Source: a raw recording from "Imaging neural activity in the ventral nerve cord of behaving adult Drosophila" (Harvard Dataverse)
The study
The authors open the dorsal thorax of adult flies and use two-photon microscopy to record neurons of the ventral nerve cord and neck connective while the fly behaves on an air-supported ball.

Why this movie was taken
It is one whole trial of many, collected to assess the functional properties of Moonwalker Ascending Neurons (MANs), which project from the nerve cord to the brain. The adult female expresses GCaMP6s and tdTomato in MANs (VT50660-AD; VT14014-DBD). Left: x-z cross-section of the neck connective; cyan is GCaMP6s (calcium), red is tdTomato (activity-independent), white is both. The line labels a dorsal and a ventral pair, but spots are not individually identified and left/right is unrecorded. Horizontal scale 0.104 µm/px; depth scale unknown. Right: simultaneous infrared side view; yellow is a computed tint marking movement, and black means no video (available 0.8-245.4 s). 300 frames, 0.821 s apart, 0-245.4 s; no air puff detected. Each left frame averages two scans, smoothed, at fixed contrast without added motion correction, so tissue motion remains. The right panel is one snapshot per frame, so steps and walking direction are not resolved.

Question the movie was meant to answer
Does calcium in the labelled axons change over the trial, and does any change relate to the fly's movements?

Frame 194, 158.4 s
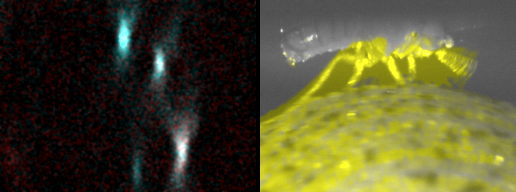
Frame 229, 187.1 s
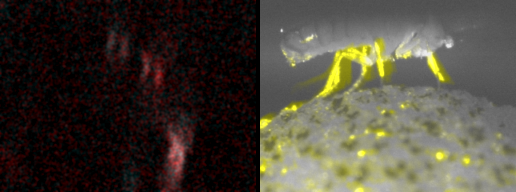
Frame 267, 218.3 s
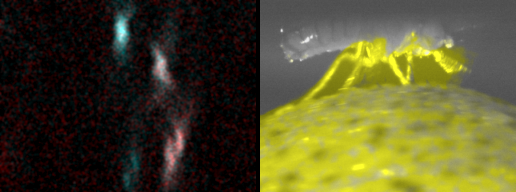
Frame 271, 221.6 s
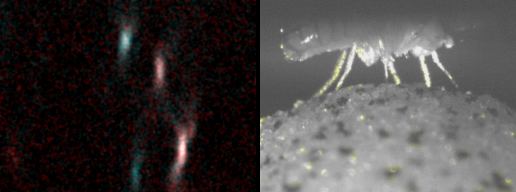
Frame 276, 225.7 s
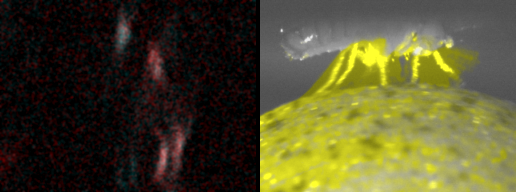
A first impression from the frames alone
Deep axon is recruited before the upper axons after full rest. Seen: after all axons reach their floor (182.2 s), the deep axon about quadruples its GCaMP6s share by 186.3 s while the upper axons remain at rest until 187.1 s. The order repeats at 236.4 s, when the deep axon rises first and the upper axons follow at 237.2-238.0 s. Earlier bouts did not show this order clearly: at 107.5-111.6 s the upper axons led. Inference: the deep axon has a lower threshold or a different preferred movement, and the order may depend on how movement starts.

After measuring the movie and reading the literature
Deep neck axons can fire without dorsal pair
In one fly a deep neck axon twice lit up about 2.5 seconds before the upper pair when the fly began to move, but this is not a fixed order: in four flies the deep axons only loosely follow the upper pair, and in the two flies where both deep axons were visible, one could be bright while its partner stayed dim.

What cannot be settled comes first. Ball direction and the raw scan rate are unavailable here, so why one axon fires before another is untested. Nor did average ball motion around calcium events separate deep from upper axons.

The reader's two events are real. At 183.9 s the ball starts moving; the deep axon's calcium ratio climbs fivefold in 2.5 s while both upper axons stay at floor until 188.0 s, when the ball stops. At 235.6 s the deep axon again rises first and the upper pair follows at 238.1 s. The red reference is steady, so tissue movement is not the cause.

They do not show a recruitment order. In this movie the deep axon leads by two or more frames in 2 of 7 onsets and is within one frame in the other 5, at the middle thresholds. From full floor at 202.8 s all three axons rise together. Across four flies, 19-22 axon comparisons per threshold favour deep-first at low thresholds and dorsal-first at high ones, none significantly. No other fly shows a fixed order.

What does repeat is looser coupling. The dorsal axons track each other at 0.95-0.96 in 4 of 4 flies; deep-dorsal correlations are 0.03-0.58 in all 12 pairings. In the 2 flies where both deep axons are visible they correlate at only 0.19 and 0.09 (rank 0.28 and 0.29). Halves of each spot agree at 0.98-0.99, and restricting to steady frames leaves the values low, so pixel noise and gross motion do not explain it. In fly 5 the left deep axon is bright while the right is dim at frames 42-46, and the reverse at 210-214. Independence is partial: 10 of 12 deep-dorsal correlations exceed every time-shifted copy, and in fly 4 the deep pair also exceeds chance.

In fly 4 after 29 s of rest the left deep axon brightens during walking and the dorsal pair follows about four seconds later, as the legs draw together. That fits the published link of dorsal events to six-leg pushes, but it is one episode in jumpy tissue; a push is my inference from snapshots.

The source labels a ventral pair and analyses only the dorsal pair. The nearest opened paper, PMC10076225, reports pushing signals in MANs and asynchronous turning pairs in other ascending neurons. What remains new is weak coupling of the deep axons in this line, in one trial from each of four flies. Their identity as ventral MANs is assumed. The test needed is to regress each deep axon on signed forward and turning velocity across all archived trials.

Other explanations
Lower threshold of the deep axon after rest: about 0.1. For: 2 main events, one fly4 onset. Against: 5 of 7 main onsets within a frame at thresholds 0.12-0.2; fly5 frame 275, one deep axon leads by 6 frames (about 5 s) and the other does not rise; rest-length link falls from rho 0.45 to 0.07 as threshold rises.
Chance order of partly independent signals: about 0.35, not separable from different tuning with these data. Pooled order is near random: deep first 10, tie 6, dorsal first 4 at threshold 0.12; 8/4/8 at 0.2; 6/1/12 at 0.3; P 0.18-0.78.
Tissue motion: about 0.03 for the two main events (steady tdTomato). It does corrupt fly4: at frame 257 the left deep axon is displaced and the mask trace for the right deep axon is wrong.
Indicator nonlinearity: about 0.05; the dorsal pair can rise within a frame from floor (main frame 248), yet threshold dependence of pooled order fits some effect of this kind.
Deep spots are not the ventral MAN pair: about 0.15, cannot be tested; affects identity only.

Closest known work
Nearest: PMC10076225 (opened, passages). Same: the MAN line was screened and MANs encode pushing and backward walking, forward walking less; other ascending pairs are synchronous (walk) or asynchronous (turn). Differs: asynchronous pairs are other cell types; ventral-dorsal MAN timing not found in the passages; Extended Data Fig. 7a could plot ventral regions and was not seen. Left as new: weak coupling of the deep axons in the MAN line, one trial in each of 4 flies (deep-deep in 2).
PMC6197219 (opened, passages): same data; dorsal synchrony matches; ventral pair not analysed.
PMC11446846 (opened, passages): ascending brake neurons that halt walking; other cells.
PMC11185702 (opened, one passage): lists moonwalker ANs as known.
PMC9411199 (opened, passages): pan-neuronal connective imaging.
PMC10168698, PMC7347388 (search only, not opened): walk-related brain activity; size-ordered motor neuron recruitment.

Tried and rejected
Fixed regions were replaced by masks following bright pixels where tissue moved. Pooled onset order at four thresholds gave no stable order. Cross-correlation of rates of change peaks at zero lag in the main movie. Event-triggered ball motion did not separate axon types. The dorsal pair at floor during sustained motion: 47% of fly4 frames against 13% and 0% for deep axons, but 24% against 22% and 11% in fly5, 9% against 12% in fly3, 2% against 0% in main; so not general. Positive control, dorsal-dorsal onset lag: mean 0.15 s at threshold 0.12 but up to 4.1 s at other thresholds.
Corrected from the first version: in fly4 after 29 s rest it is mainly the left deep axon that brightens; the right stays mostly red, and its early-lead score is partly a tissue-jump error.
Could processing produce it? Averaging two scans and 0.82 s frames cannot make a 3-4 frame gap with steady tdTomato. Contrast is fixed; saturation was under 0.5% in all regions. Averaging does double the spots during jumps, and one excerpted trial per fly out of about ten may not be typical. Some fly5 onsets follow air puffs.

